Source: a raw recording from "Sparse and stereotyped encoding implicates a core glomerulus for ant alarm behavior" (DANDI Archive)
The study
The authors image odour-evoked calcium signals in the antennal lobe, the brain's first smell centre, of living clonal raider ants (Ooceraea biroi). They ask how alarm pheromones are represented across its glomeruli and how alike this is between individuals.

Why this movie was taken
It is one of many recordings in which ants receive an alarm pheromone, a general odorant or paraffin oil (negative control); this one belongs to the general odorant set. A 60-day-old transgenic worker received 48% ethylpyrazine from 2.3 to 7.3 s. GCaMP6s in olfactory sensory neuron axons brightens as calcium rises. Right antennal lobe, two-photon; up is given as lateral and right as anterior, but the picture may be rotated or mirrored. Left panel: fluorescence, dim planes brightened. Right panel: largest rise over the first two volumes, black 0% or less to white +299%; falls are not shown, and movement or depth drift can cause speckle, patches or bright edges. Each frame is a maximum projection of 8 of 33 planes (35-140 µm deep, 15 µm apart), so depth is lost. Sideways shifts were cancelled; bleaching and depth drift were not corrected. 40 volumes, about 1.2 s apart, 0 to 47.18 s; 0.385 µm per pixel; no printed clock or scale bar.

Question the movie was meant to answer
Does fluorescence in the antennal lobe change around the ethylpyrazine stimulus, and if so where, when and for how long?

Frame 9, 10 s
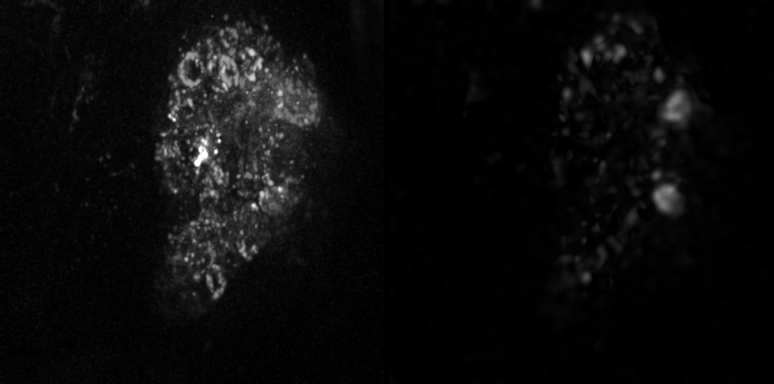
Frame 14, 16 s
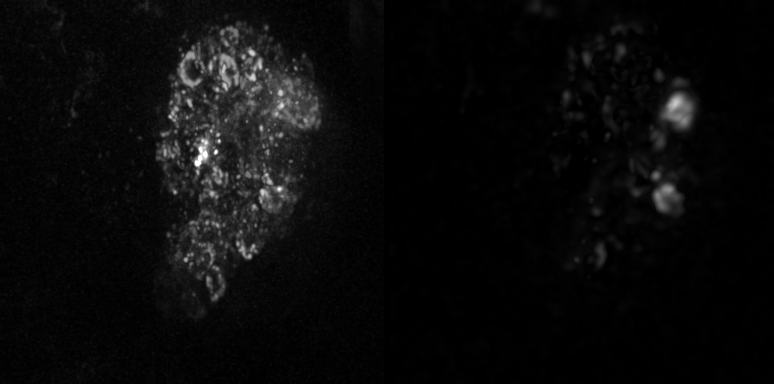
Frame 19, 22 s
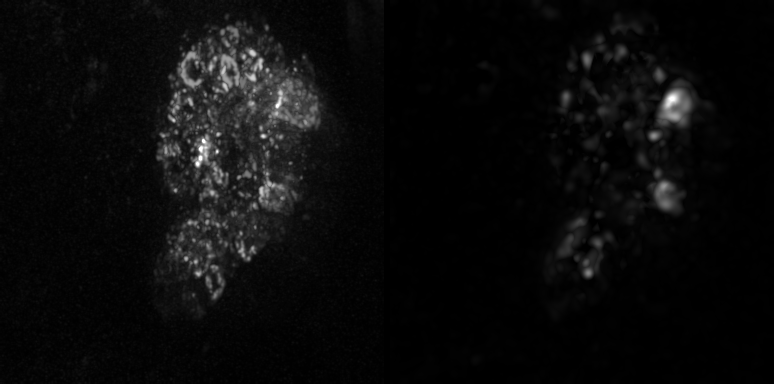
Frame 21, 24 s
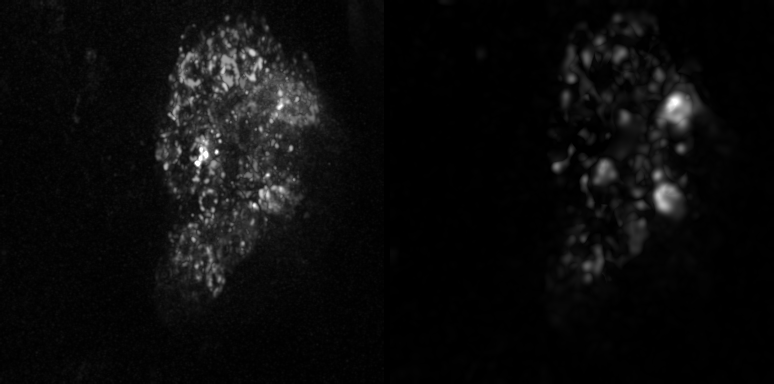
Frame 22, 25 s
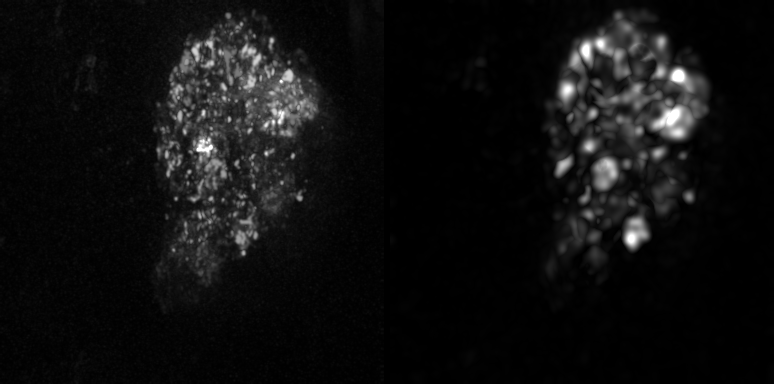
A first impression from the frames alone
Calcium in one glomerulus keeps climbing for about 20 s after the odour nominally ends and has only partly fallen 40 s after. Seen: the rise is compact from 10 s (over 90%), reaches about 135% by 16 s and about 180% at 27 s, and is still about 110% at 42-47 s. It re-forms after each lobe shift. Known: GCaMP6s usually fades over seconds once calcium is cleared, so slow decay could delay a fall but not produce a continuing climb. Inference: sensory axons of one receptor type probably keep firing, through lingering odour, slow unbinding or a true after-discharge. Slow local depth drift or gradual loss of presynaptic inhibition could also ramp the signal. The sustained response is already noted; the unexplained part is the ramp.

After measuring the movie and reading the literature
One smell-map unit brightens long after odour stops
After a five-second puff of ethylpyrazine, one spot in the ant's smell centre kept brightening for roughly 10 to 25 seconds after the puff nominally ended, in three of four recordings (two of three ants) and not with plain oil in the one control, but whether odour was still present at the antenna was not measured.

A glomerulus collects axons of sensory neurons, usually of one receptor type, so its calcium shows how strongly that channel is driven. One anterior-lateral glomerulus of a raider ant was reported to keep brightening after a 5 s ethylpyrazine puff that nominally ended at 7.3 s.

First, what is missing. No odour measurement at the antenna, electrical recording, reference colour or full-depth registration was available, so the cause is untested. One of three ants did not show the effect: nowhere in its lobe was there a ramp above 0.6% per second.

The observation itself holds in 3 of 4 ethylpyrazine movies, from 2 of 3 ants. In the main movie, using frames where the rest of the lobe was settled, the spot rose from 112% at 9-13 s to 177% at 21-25 s, with a single settled frame at 209% and 137% at the end. In a second trial in the same ant it rose from 106% to about 170% and was flat from 17-20 s, a shorter climb than the first reader described. In another ant it rose from 149% to 367% around 30 s and stayed at 325%. With paraffin oil, in the one control movie, the site read 0-4% whenever the lobe was at its baseline position.

Processing artefacts were tested. The movies show the largest value among 8 planes against a two-volume baseline, and the lobe shifts near onset, so percentages may be inflated. Yet a raw baseline taken after the shift still gives a three-fold rise in the second ant, and in the repeat the spot stays at 132-173% when the lobe returns to its starting position. Including lobe position leaves the slopes at 5.6, 3.8 and 13.0% per second.

Slow indicator decay cannot create such a rise (established knowledge), so continued input to this channel is likely (inference). I favour lingering or slowly released odour, about 60%, over activity that outlasts odour, about 17%. The group's methods describe a 3 s delay and parafilm around the antennae, so odour may come later and stay longer than nominal; washout alone would still give a fall.

The source paper could not be opened and may plot this. The follow-up averages peaks at frames 9-14, before the maximum here, and the text I read mentions slow dynamics only for 3-hexanone. The nearest known result opened is sustained firing and prolonged terminal calcium after intense odour in flies. What remains new is the length of the climb. The deciding test is an odour trace at the antenna together with antennal recording and full-depth imaging at several concentrations.

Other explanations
1. After-discharge without remaining odour, about 17%. For: confined to one or two glomeruli. Against: receptor selectivity explains confinement equally well; nothing here separates odour from after-discharge.
2. Waning presynaptic inhibition or recovery from depolarisation block, about 10%. For: turns falling odour into rising calcium. Against: no early peak and dip in rec_15994608; the fly inhibition effect acts over seconds.
3. Slow GCaMP6s or calcium clearance alone, under 5%. It prolongs a fall; it cannot create such a rise without continuing input (established knowledge).
4. Movement or depth drift, about 5% for the ramp's existence. For: baselines are two volumes, lobe shifts occur in all movies near onset, and single frames are distorted; the modest climb in the alarm-pheromone movie may be movement. Against: baseline-position, covariate, post-shift baseline and whole-lobe scan tests.
5. Later stimulus than stated, contributory. Methods: 3 s delay, baseline frames 1-5 'before calcium responses were typically detected'. If odour really ended a few seconds after 7.3 s, the repeat's overhang falls to several seconds; those in the main movie and second ant stay above about 10 s.
Remainder: unspecified.

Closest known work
Nearest opened: PMC4994068 (passages). Fly olfactory neurons keep firing after intense 1 s pulses, with prolonged calcium in axon terminals and GABA sharpening. Same: strong odour outlasted by sensory-axon activity. Left as new: a climb lasting 10-25 s, in an ant.
PMC11265976 (opened): same species, sensor and odour panel; 3-hexanone responses in PGb decline more slowly in old ants. Differs: slower decline, not a climb, other odour.
PMC5960692 (opened, passages): on, off and prolonged calcium responses in fly sensory axons with a checked odour pulse; most positive responses reach baseline within 20 s.
PMC2841603 (abstract opening only): odour imaging in Camponotus ants.
PMC13733831 (opened, short text, no matching passage).

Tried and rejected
Could the processing have made it? The picture is a maximum over 8 of 33 planes, dF/F is the largest among planes, the baseline is two volumes, and falls are hidden. This can create patches and inflate percentages after a shift, and can switch between planes; 3D registration was impossible. But raw fluorescence rises too, the ramp survives a post-shift raw baseline in rec_15994608 and baseline-position frames in the same-ant movies, and the whole-lobe scan singles out this spot in all three positive movies. Clipping: rejected with the 25th percentile. Early null disks were superseded by the full scan.
Rejected as controls: the lower second glomerulus (position-dependent, no match at the guessed site in rec_15994608); the alarm-pheromone movie as proof that the rig clears fast (movement, and an area there also climbs modestly).
Measurements against: no ramp in rec_15991077; plateau by about 17-20 s in the repeat; the main maximum rests on one settled frame; dF/F in settled frames correlates with residual lobe position (r -0.35, 0.57, 0.69 for main, repeat, second ant), though the time slope stays 5.6, 3.8 and 13.0 %/s with position included. Matching between ants is by position only. Searches did not return the supersustained fly papers recalled from memory, so they are not cited.

